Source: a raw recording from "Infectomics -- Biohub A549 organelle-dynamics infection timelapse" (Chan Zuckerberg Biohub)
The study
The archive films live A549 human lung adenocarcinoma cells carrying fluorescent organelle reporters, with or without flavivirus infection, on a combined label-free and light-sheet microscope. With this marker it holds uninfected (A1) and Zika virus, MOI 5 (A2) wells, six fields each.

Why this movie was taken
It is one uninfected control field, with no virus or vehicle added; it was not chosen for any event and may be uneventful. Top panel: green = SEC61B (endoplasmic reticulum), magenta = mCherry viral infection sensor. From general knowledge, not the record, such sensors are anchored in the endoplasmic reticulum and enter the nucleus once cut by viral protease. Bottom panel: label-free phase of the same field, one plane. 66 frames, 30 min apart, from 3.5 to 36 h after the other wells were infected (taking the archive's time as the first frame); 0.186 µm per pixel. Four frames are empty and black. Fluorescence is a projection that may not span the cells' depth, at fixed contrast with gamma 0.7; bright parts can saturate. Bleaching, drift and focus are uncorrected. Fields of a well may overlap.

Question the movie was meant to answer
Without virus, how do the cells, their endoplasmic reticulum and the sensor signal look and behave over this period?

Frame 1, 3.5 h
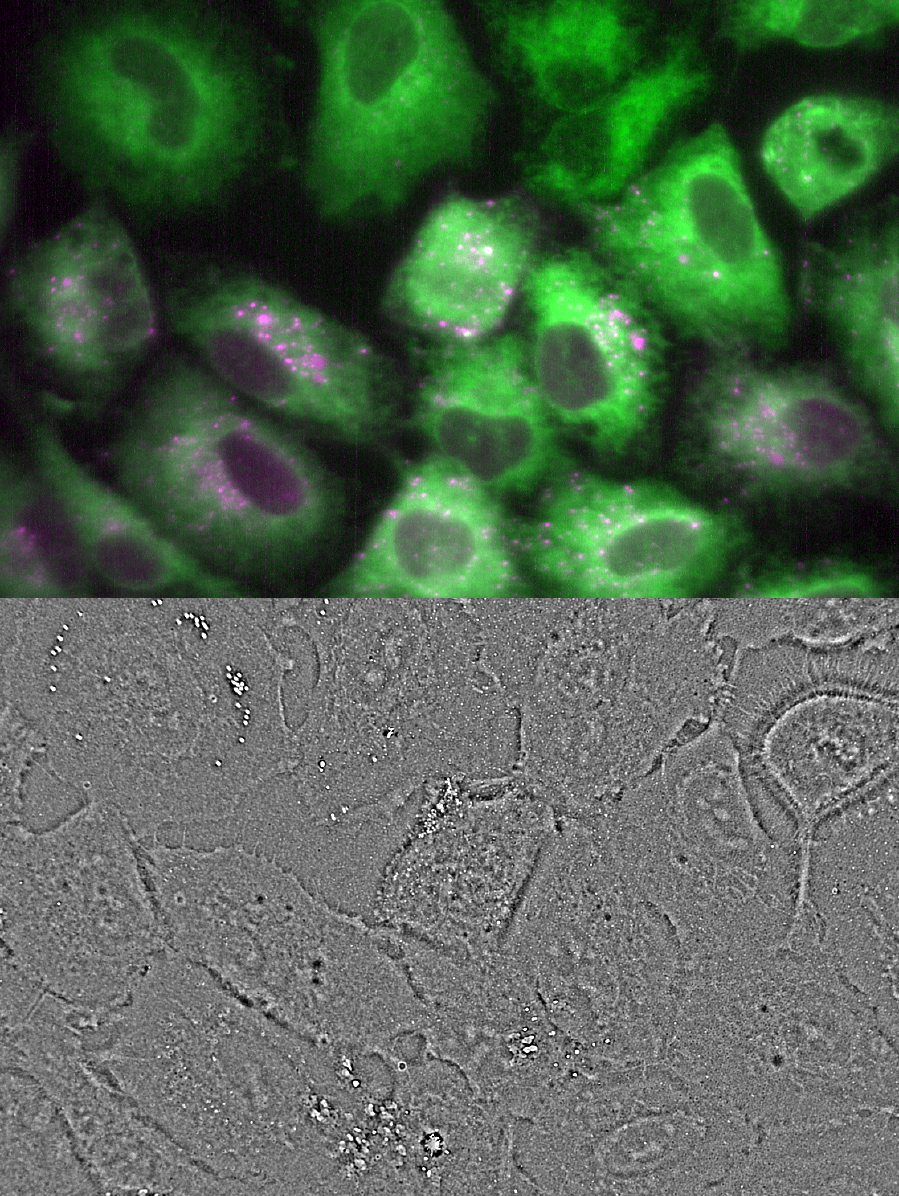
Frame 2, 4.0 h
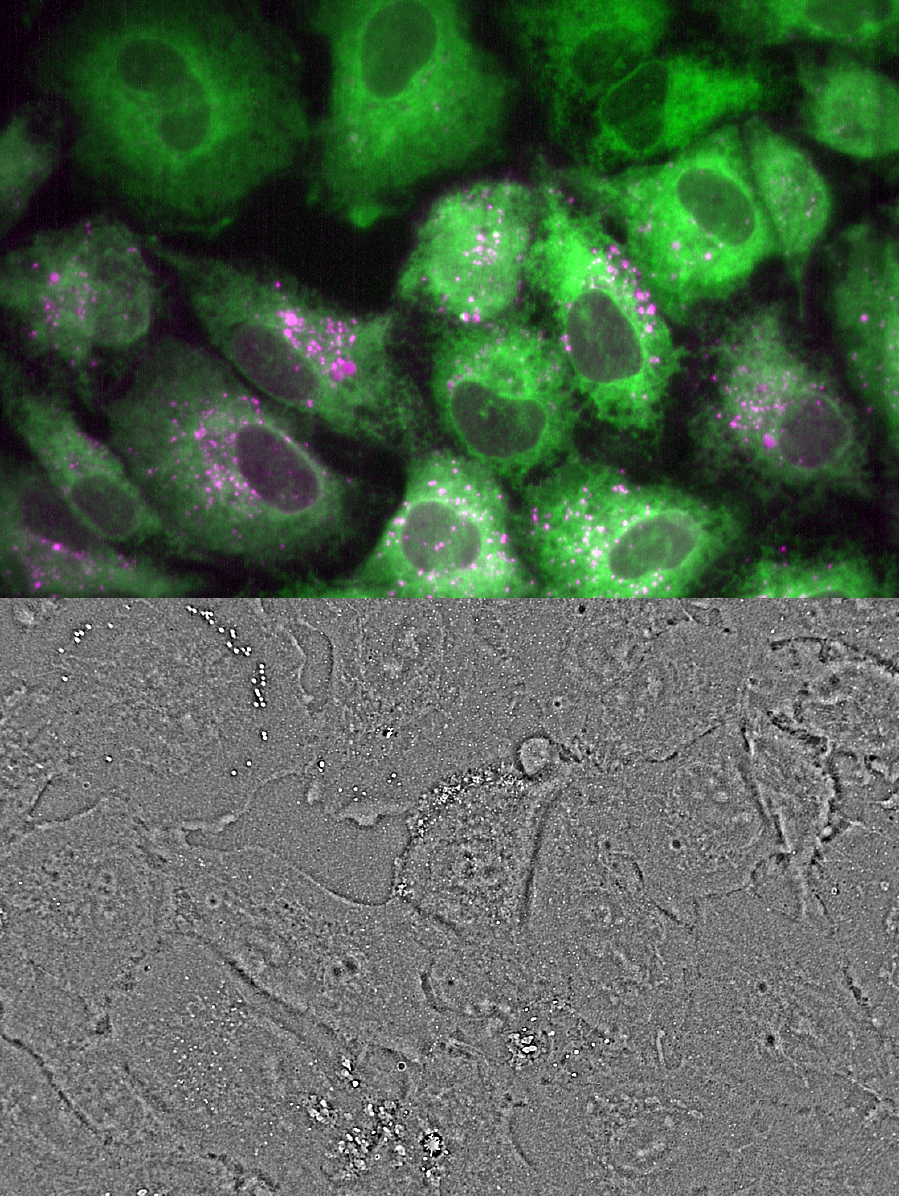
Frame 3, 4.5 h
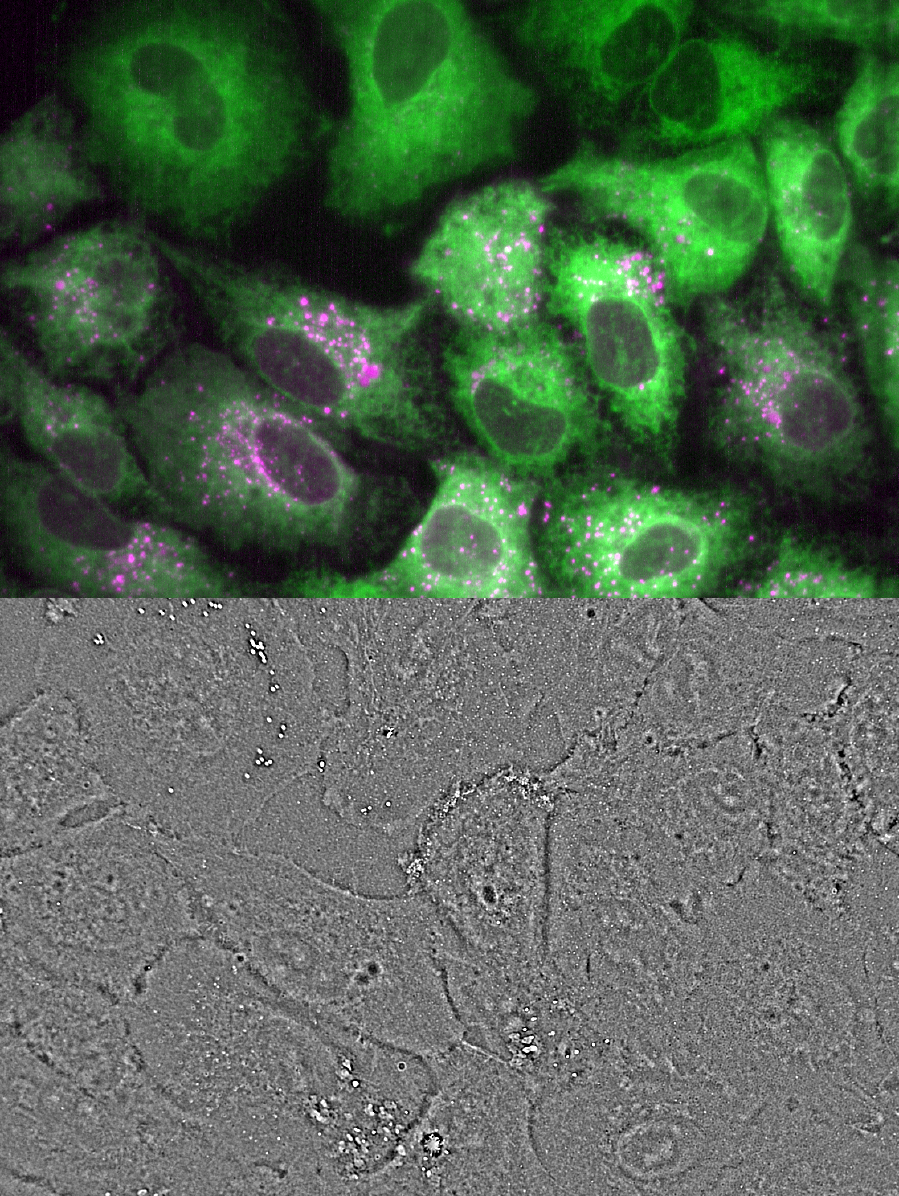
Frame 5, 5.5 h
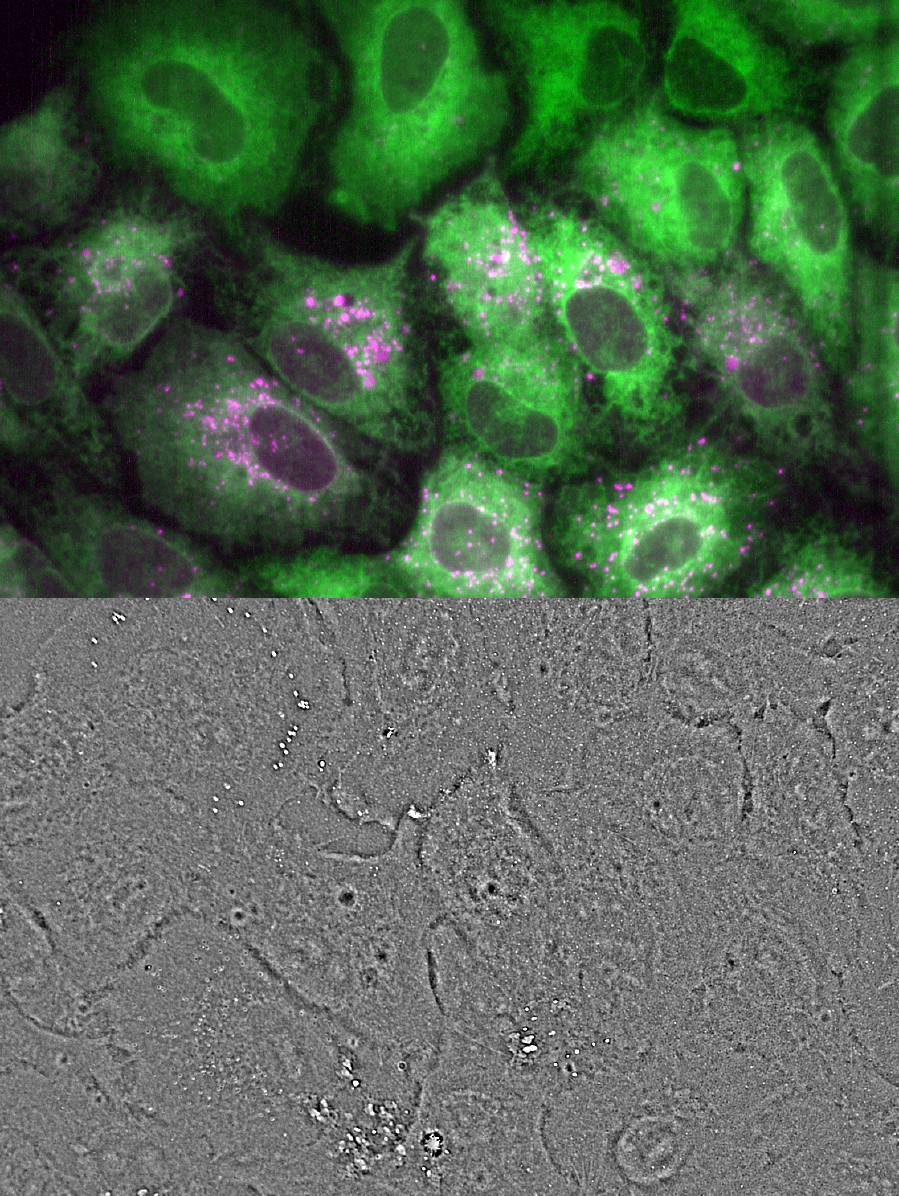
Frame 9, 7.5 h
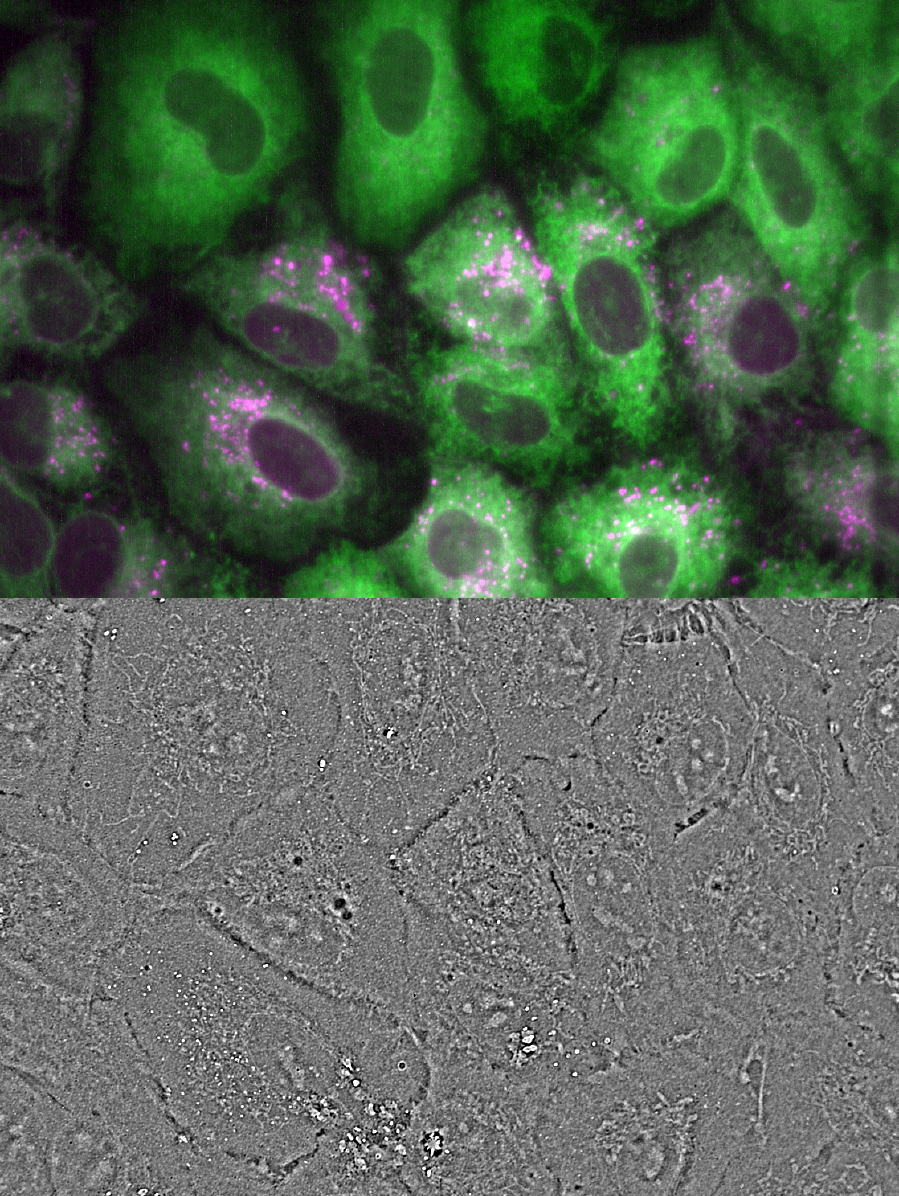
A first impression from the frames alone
Nuclear lobes open and refold for about a day within one lineage. Seen: the mother is bilobed until 8.5 h and divides at about 9 h. Its lower daughter has one oval nucleus at 10 h and about three SEC61B-separated round lobes at 13.5 h. It becomes nearly single at 15 and 18 h, then two-lobed again, and is still lobed at 36 h, with no further rounding. Established: the envelope is continuous with the ER, so SEC61B lines inside a nucleus can mark folds. Inference: a soft or over-large envelope, or lobing passed on through a chromosome or ploidy defect, keeps buckling and unfolding. About 26 h without a second division also allows a slowed cell cycle. Inheritance rests on a single lineage.

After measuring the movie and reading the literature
Cell nuclei fold into lobes and partly reopen
In this uninfected lung cancer cell the nucleus is smooth after division, looks like three lobes within an hour, partly rejoins and ends two-lobed; a few unrelated cells picked from other fields change in similar ways, so it does not look special to this family.

The tests that would settle the cause, 3D stacks with DNA and lamin labels and a force perturbation, cannot be run on these projections. What follows is shape only.

The shape changes are real. The mother's nucleus is kidney-shaped or two-lobed for 5 h before dividing at about 9 h. An ER-bright band between the lobes comes and goes: barrier 0.79 at frame 2, 0.54 at 8 and 0.17 at 9, against 0.13-0.21 in a smooth neighbour. Her lower daughter has one smooth nucleus until 12.5 h, is trefoil at 13 h, looks like three discs at 13.5 h and trefoil again at 14 h. Two discs separate at 16 h and partly rejoin by 17 h (0.67, 0.40, 0.30). The measurement is weaker than the eye: at 13.5 h two of the three discs are divided by only 0.35, and afterwards the barrier never returns to the control range. From about 19.5 h a large body with one small lobe persists to 36 h, swinging round the cell and disappearing from view at frame 48. Focus, duplication and saturation do not explain the transitions. The projection could: a lobe linked above or below the imaged depth would look separate, and turning accounts for part of the later change.

Folding is therefore supported as a description; envelope softness or excess is untested. A barrier falls again in 3 of 4 cells measured: mother, daughter and one cell of field 002000. The fourth, in the Zika well, was measured only while its lobes formed. By eye, one cell or family per movie shows lobed nuclei in 5 of 5 other movies. These were picked, not counted.

The lineage reading is not supported. Of four daughters of two lobed mothers, one became persistently lobed, after starting smooth; one sister here is only partly in view. In field 001001 a smooth-nucleus mother gave two daughters with folded nuclei, the first reader's own refuting condition, in one family and with possible overlap late. A weak bias remains possible. Cell-cycle slowing cannot be judged from one cell followed for 26 h.

The record has no paper. The nearest known work reports nuclear folds in untreated MCF10A cells that come and go at low density and persist at high density (PMC13650492); blebs that form after mitosis, transient or long-lived, are also described (PMC13761373). What is left is an A549 example of deep lobes. The practical caution is limited to what was seen: in these movies a two- or three-lobed nucleus in one frame need not mean several nuclei.

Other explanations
1) A stably lobed nucleus turning or tilting through a projection of limited depth: about 25% as the main cause, and likely contributing. For: the small lobe swings from upper left (frame 24) to upper right (43) and vanishes at 48; lobes are persistent for the last 15 h; the barrier can drop without any real opening. Against: the outline goes from smooth to trefoil at 19-20 after six smooth frames, and 000000 becomes and stays smooth. 2) Lobing inherited through a chromosome or ploidy defect: about 5%; DNA unmeasured, few divisions. 3) Separate nuclei or micronuclei: under 5%; the lobes come from one smooth nucleus and the barrier falls to 0.22-0.31, though it does not return to the control range. 4) Overlapping cells or imaging fault: under 2% for the main cell. Slowed cell cycle: not testable from one cell followed about 26 h.

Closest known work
Nearest: PMC13650492 (opened at passages): inward nuclear folds, frequent in MCF10A and rare in RPE1, appear and disappear in untreated low-density live culture as neighbours crowd and separate, last longer at high density, without rupture or detectable DNA damage. Same: partly reversible folds in untreated epithelial cells, more persistent late in a filling field. Differs: A549, an ER marker, deep lobes; crowding was not measured here. PMC13761373 (opened at passages): nuclear blebs typically form within 12 h after mitosis and either last, many to the next mitosis, or are reabsorbed within hours (fibroblasts; HT1080). Same: onset after division, transient and persistent protrusions. Differs: rupture-prone herniations. Abstract only: PMC12910434, PMC9376816 (nuclear drop model), PMC8534263 (lobulated nuclei, ZO-2 knockdown). What is left as new: an A549 example with deep lobes, seen with SEC61B.

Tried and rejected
Outline segmentation failed on 9 of 10 mother frames and 15 of 52 daughter frames, so solidity only supports; the barrier measure uses hand-placed seeds on chosen frames. Field overlap to recover the cropped sister: no consistent shift. Inheritance looked at in two other divisions, by eye: not supported. Searches for a microtubule/dynein cause and A549 time-lapse lobing: no direct match. Prevalence of lobed nuclei and crowding were not measured.

